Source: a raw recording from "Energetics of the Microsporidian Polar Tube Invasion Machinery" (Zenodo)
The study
The authors film live spores of the microsporidian Anncaliia algerae in a polar tube firing (germination) assay, in media thickened with 0, 0.5, 1, 2, 3 or 4% methylcellulose, as part of work on the energetics of the polar tube invasion machinery. Methylcellulose raises the viscosity of the medium; 0% is the control.

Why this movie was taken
It is one recording of a collection made to compare individual spores across the methylcellulose conditions; this is spore 6 at 2%. It is a single greyscale channel of high-speed transmitted light (exact contrast method uncertain), with no fluorescent marker: brightness reflects refraction and focus, not a label. Field 49.4 by 60.7 µm, 0.1524 µm per pixel; 221 frames, 7.59 ms apart (about 132 per second), 0 to 1.67 s. Time 0 is only the clip start; the germination trigger, its timing and the temperature are unknown. The authors cropped the clip in space and time around one spore, but several spores are in view, and the record does not say which one is spore 6. All frames are kept, with light smoothing and a fixed nonlinear contrast curve that boosts faint detail.

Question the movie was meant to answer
What, if anything, do the spores do in 2% methylcellulose during the clip, where, and how fast?

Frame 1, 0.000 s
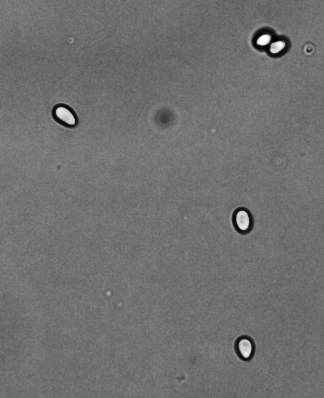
These are dormant-looking spores of *Anncaliia algerae*, a parasite that infects by injecting itself into a host cell. From other work, each spore has a stiff wall of protein and chitin, thinner at the apical end, and packs a polar tube anchored at that end and coiled around the infectious cargo (sporoplasm and nuclei), with a vacuole at the rear. On germination, internal pressure, thought to come from osmotic water uptake and swelling of the posterior vacuole, breaks the apical wall. The tube then shoots out, probably by turning inside out, reaches many times the spore's length within about a second or two, and carries the cargo through it. Methylcellulose thickens the medium, so the assay asks how added external drag affects firing and what that says about where the energy is spent.

At clip start, all five spores, including a touching pair, look unfired. Each is a compact oval about 4 µm long with a strongly refractile interior, as expected of a sealed, densely packed spore, and no tube leaves any of them. The lowest spore narrows toward one end, but shape alone does not identify the apical pole. Pressure is invisible here, so whether any spore is already primed to fire cannot be told.

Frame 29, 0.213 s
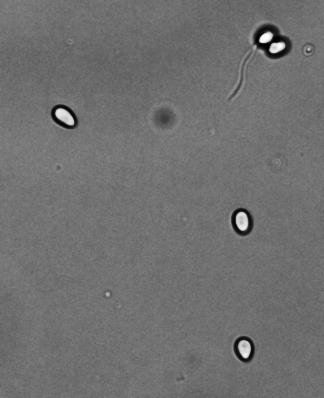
One spore has begun to germinate: the upper member of the touching pair is firing its polar tube from the end of its long axis that faces away from its partner, which marks its apical pole. Nothing protrudes at 0.121 s; a nub is clear by 0.137 s, so the wall probably gave way between these times. The tube is about 2.5 µm long at 0.175 s and nearly 10 µm at 0.213 s, more than twice the spore's length. Extension therefore speeds up from roughly 60 to 190 µm/s, despite the thickened medium.

The firing spore shifts about 0.7 µm away from the tube, probably recoil as the tube pushes against viscous fluid. The tube's gentle bends may reflect drag on a flexible shaft. The spore's interior stays strongly refractile, suggesting much of its contents remains inside; no cargo is distinguishable in the tube. Its partner is nudged round by about 10°, and a faint dark patch inside it pales as it turns, so internal shading depends partly on orientation. The partner and the other three spores remain unfired, so firing is decided spore by spore.

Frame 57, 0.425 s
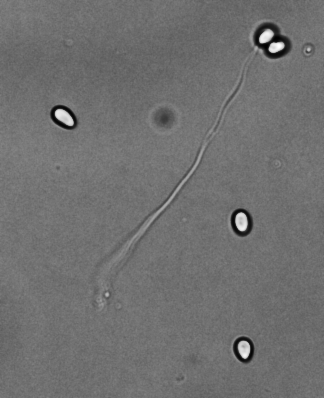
The polar tube is still being deployed, but its fast phase ends in this interval. The tip advances at roughly 250 µm/s up to 0.251 s, about 350 µm/s by 0.281 s and nearly 290 µm/s by 0.319 s, then only about 100 and finally 40–60 µm/s. The tube now spans about 47 µm, more than ten spore lengths. The slowing could reflect waning driving pressure, rising friction along a longer tube, or nearly all the coil being spent. However, the distal third blurs, so the tube is probably leaving the focal plane and the late speeds underestimate true extension.

The proximal bends stay in place while the tip races ahead, which favours growth by eversion at the tip over the whole shaft being pushed out from the spore. A small granular cluster appears at the tip by 0.387–0.425 s, beside a particle already there. It may be emerging contents or a convoluted tip; it cannot yet be called sporoplasm. The firing spore remains refractile, but its interior dims slightly and broadens while no unfired spore dims. That hints at changing contents, although the spore also turns by about 10°. The other four stay unfired.

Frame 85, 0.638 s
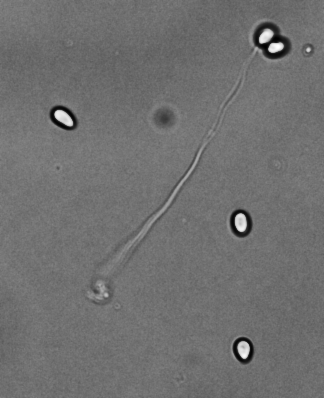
The polar tube has stopped extending across the imaged plane, but its far end is still active. The end stays about 45 µm from the spore and no longer advances, while the granular cluster there gathers into a compact mass 3–4 µm across by about 0.5 s. It then keeps changing shape, narrowing by 0.569 s and becoming lobed again by 0.638 s.

This restless rearrangement probably means that tube is still everting but folding or growing in depth, perhaps against the glass. Extruded microsporidian tubes are generally 50–500 µm long (PMC10468886), so unseen length is plausible. Sporoplasm emerging from the tip could also make a growing mass, but no smooth, rounded droplet is visible, so cargo delivery remains unproven.

The proximal shaft holds its bends, so any continuing deployment is not pushing the whole tube forward. The fired spore is still refractile and clearly not empty, yet its interior keeps dimming slowly while the unfired spores brighten slightly. Its contents are therefore probably changing, though tilt could contribute. The other four remain unfired.

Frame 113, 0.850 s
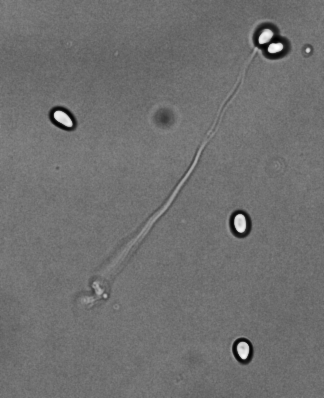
The polar tube's far end is still rearranging, but far more slowly. The lobed mass opens into an angular structure with one arm reaching sideways, away from the shaft's line. This arm lengthens from about 2.6 to 3.7 µm by 0.75 s, averaging about 10 µm/s, some thirty-fivefold below the peak firing speed. It then gains no more length in the imaged plane. Its paired edges around 0.68–0.71 s look more like a short length of tube than a droplet, which favours folded or redirected tube over released sporoplasm. From about 0.75 s the arm's end blurs, so it is probably moving out of focus and true extension may continue in depth. Residual eversion would fit, but so would slow relaxation of a bent tip in the viscous medium.

The shaft keeps its bends, so little force seems to be bending or dragging it now. The fired spore remains refractile, though slightly dimmer than before, no cargo is identifiable in the tube, and the other four spores stay unfired.

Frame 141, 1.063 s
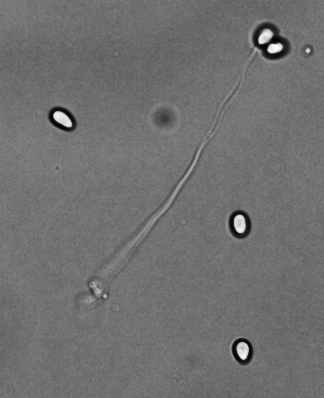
The polar tube is probably still extending, but now in depth, out of the focal plane. The sideways arm no longer lengthens and its end blurs, yet from about 0.94 s a faint, strongly defocused patch emerges just beyond it and strengthens steadily to 1.063 s. Slow eversion of hidden tube would produce this; an arm sinking away from focus or material gathering at an unseen opening could also contribute. No speed can be given for motion along the depth axis.

The shaft keeps the same bends along its whole visible length, and the compact mass stays about 45 µm from the spore, rounding slightly. The visible tube is thus stationary while its far end remains active, so the still shaft does not show that driving pressure is spent. In *A. algerae*, cargo emerges after a static phase in which tube length does not change (PMC10381864), so a quiet shaft is also what waiting for cargo would look like.

No bulge moves along the shaft. The fired spore stays refractile but continues to dim slowly, so emptying and cargo delivery remain unproven. The other four spores are still unfired.

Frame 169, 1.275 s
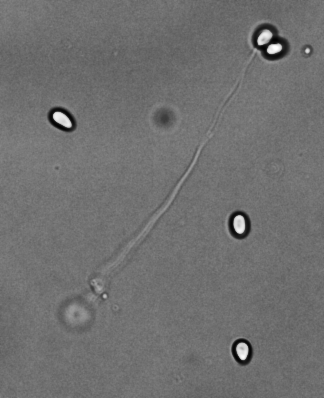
The fired spore is probably now delivering its cargo. Just beyond the blurred arm, the defocused patch strengthens until 1.222 s; then, by 1.237 s, a rounded body 3–4 µm across stands there, about 5 µm from the compact mass. It stays in place and roughly doubles in contrast by 1.275 s. Its sudden arrival, droplet shape and spore-like size fit sporoplasm emerging and rounding up, though blur makes its size uncertain and it is unlabelled.

The tube and spore change in step with it. From about 1.24 s the shaft loses roughly a third of its contrast, first 10–20 µm from the spore and about 20 ms later at 27–35 µm. The field's focus is steady, so this looks like the rear of the cargo sweeping outward and leaving a thinner tube. The compact mass starts moving back toward the spore, about 0.4 µm by 1.275 s, and the spore eases toward the tube. That fits the shortening described once sporoplasm is released (PMC10468886). A dark spot also begins to form inside the fired spore at about 1.26 s, a second sign that its contents are changing. A 0% spore in this collection shows the same droplet and shaft thinning together. The other four remain unfired.

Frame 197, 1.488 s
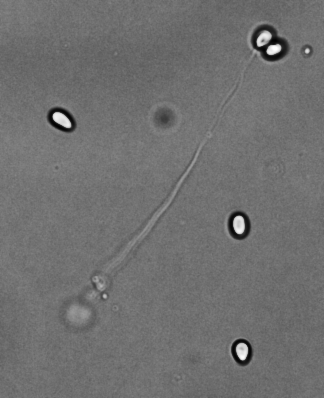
The fired spore's contents are rearranging, while the rounded body, probably its sporoplasm, sits almost still beyond the tube. The dark spot inside the spore is plain by about 1.3 s and deepens quickly to 1.43 s, then more slowly. The spore does not turn meanwhile, and the faint shading inside unfired spores stays constant, so focus or tilt cannot easily explain it. It lies near the spore's centre and fits a lower-density region left by departing contents or a changed vacuole.

The rounded body stays 3–4 µm across and, after a small gain by 1.3 s, neither grows nor gains contrast, so no further bulk delivery is evident. Its centre becomes more uniform, from settling contents or a small depth shift.

The polar tube is shortening slightly. The compact mass creeps another half micrometre back toward the spore, and the spore eases about 0.2 µm toward the tube, as expected of an elastic tube relaxing once cargo has left. Its proximal part fades further, consistent with drainage or slight defocus. The small bead about 15 µm along the shaft is most likely a particle that lay there before the tube arrived, not cargo in transit. The other four spores remain unfired.

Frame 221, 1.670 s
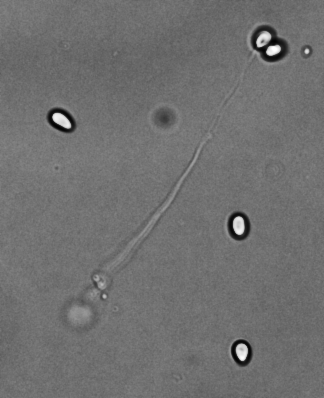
The fired spore and its tube are settling after probable cargo delivery. The dark spot inside the spore becomes darker and more elongated, while the shading inside all four unfired spores stays steady. That supports real internal rearrangement, such as a low-density space left by departed contents or a changing vacuole. The spore still looks refractile, so complete emptying is not shown.

The polar tube's proximal third fades further, which fits drainage, though slight local defocus could add to it; the middle of the shaft holds its contrast. The compact mass creeps back by another 0.2 µm, so the tube's shortening is nearly over. The rounded body, probably sporoplasm, stays 3–4 µm across and shifts less than 0.2 µm toward the shaft, so it shows no sign of further filling.

By clip end, one of five spores has fired in 2% methylcellulose. Its tube crossed about 45 µm within roughly 0.3 s, peaking near 350 µm/s, and the rounded body appeared about 1.1 s after firing began. Without a 0% control here, viscosity's effect cannot be judged.

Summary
An *Anncaliia algerae* spore is a walled, pressurised capsule. Other work shows that it fires a coiled polar tube, probably by turning it inside out, and sends its infectious sporoplasm through it. All five spores began unfired. Between 0.121 and 0.137 s, one of a touching pair broke open at its apical pole. Its tube accelerated to about 350 µm/s by 0.28 s, then slowed, spanning about 45–47 µm by 0.425 s. Its early bends stayed in place while the tip advanced, which favours growth at the tip.

The far end then stopped advancing but kept rearranging. A side arm crept outward at about 10 µm/s until about 0.75 s, and from 0.94 s a defocused patch grew beyond it. Between 1.222 and 1.237 s, a blurred, rounded body 3–4 µm across appeared there, probably sporoplasm. Within about 50 ms the shaft lost a third of its contrast, the tube began to shorten and a dark spot started forming inside the still-refractile spore. The other four spores never fired.

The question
The movie answers this partly. In 2% methylcellulose, one of five spores fired. The 0.137–0.213 s frames show the start, those up to 0.425 s show the fast extension and slowing, and 1.222–1.275 s shows the rounded body arriving, about 1.1 s after firing began. Peak speed was about 350 µm/s, and the tube reached at least 45–47 µm within roughly 0.3 s. Reviews give up to 300 µm/s and about 1.6 s for the whole process in this species (PMC10468886).

Tube length and late speeds are minimum estimates because the distal tube left focus. Cargo delivery is probable, not proven, since the body is unlabelled. One firing spore cannot show what viscosity did: another 2% spore in this collection advanced at only about 160 µm/s, and one 0% spore at about 340 µm/s. One in five is not a germination rate.

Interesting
1. The rounded body appeared about 0.8 s after tip advance had stopped in the imaged plane. Cargo may pass the tube slowly, or hidden tube may still have been everting. The defocused patch growing where the body later appeared favours some hidden extension. Fast three-dimensional imaging with labelled nuclei and membrane would separate these, across viscosities.

2. The fired spore dimmed slowly from firing onward, and its dark spot began within about 30 ms of the rounded body and then deepened. This could be space left by departed cargo, or the posterior vacuole changing shape. I am fairly confident the late change is internal, because the spore did not turn and the unfired spores were steady, but not of its identity. A vacuole-membrane dye and a nuclear label would help.

3. Against a slow drift shared by the other spores, the firing spore recoiled by about 1 µm and turned beside its partner. It eased back by about a quarter of a micrometre once the rounded body appeared, while the far end of the tube moved about 1 µm toward the spore. An elastic tube relaxing after cargo exit would do both; tubes are reported to shorten after sporoplasm release (PMC10468886). Tracking isolated spores across viscosities, alongside a drag model, could estimate the forces.

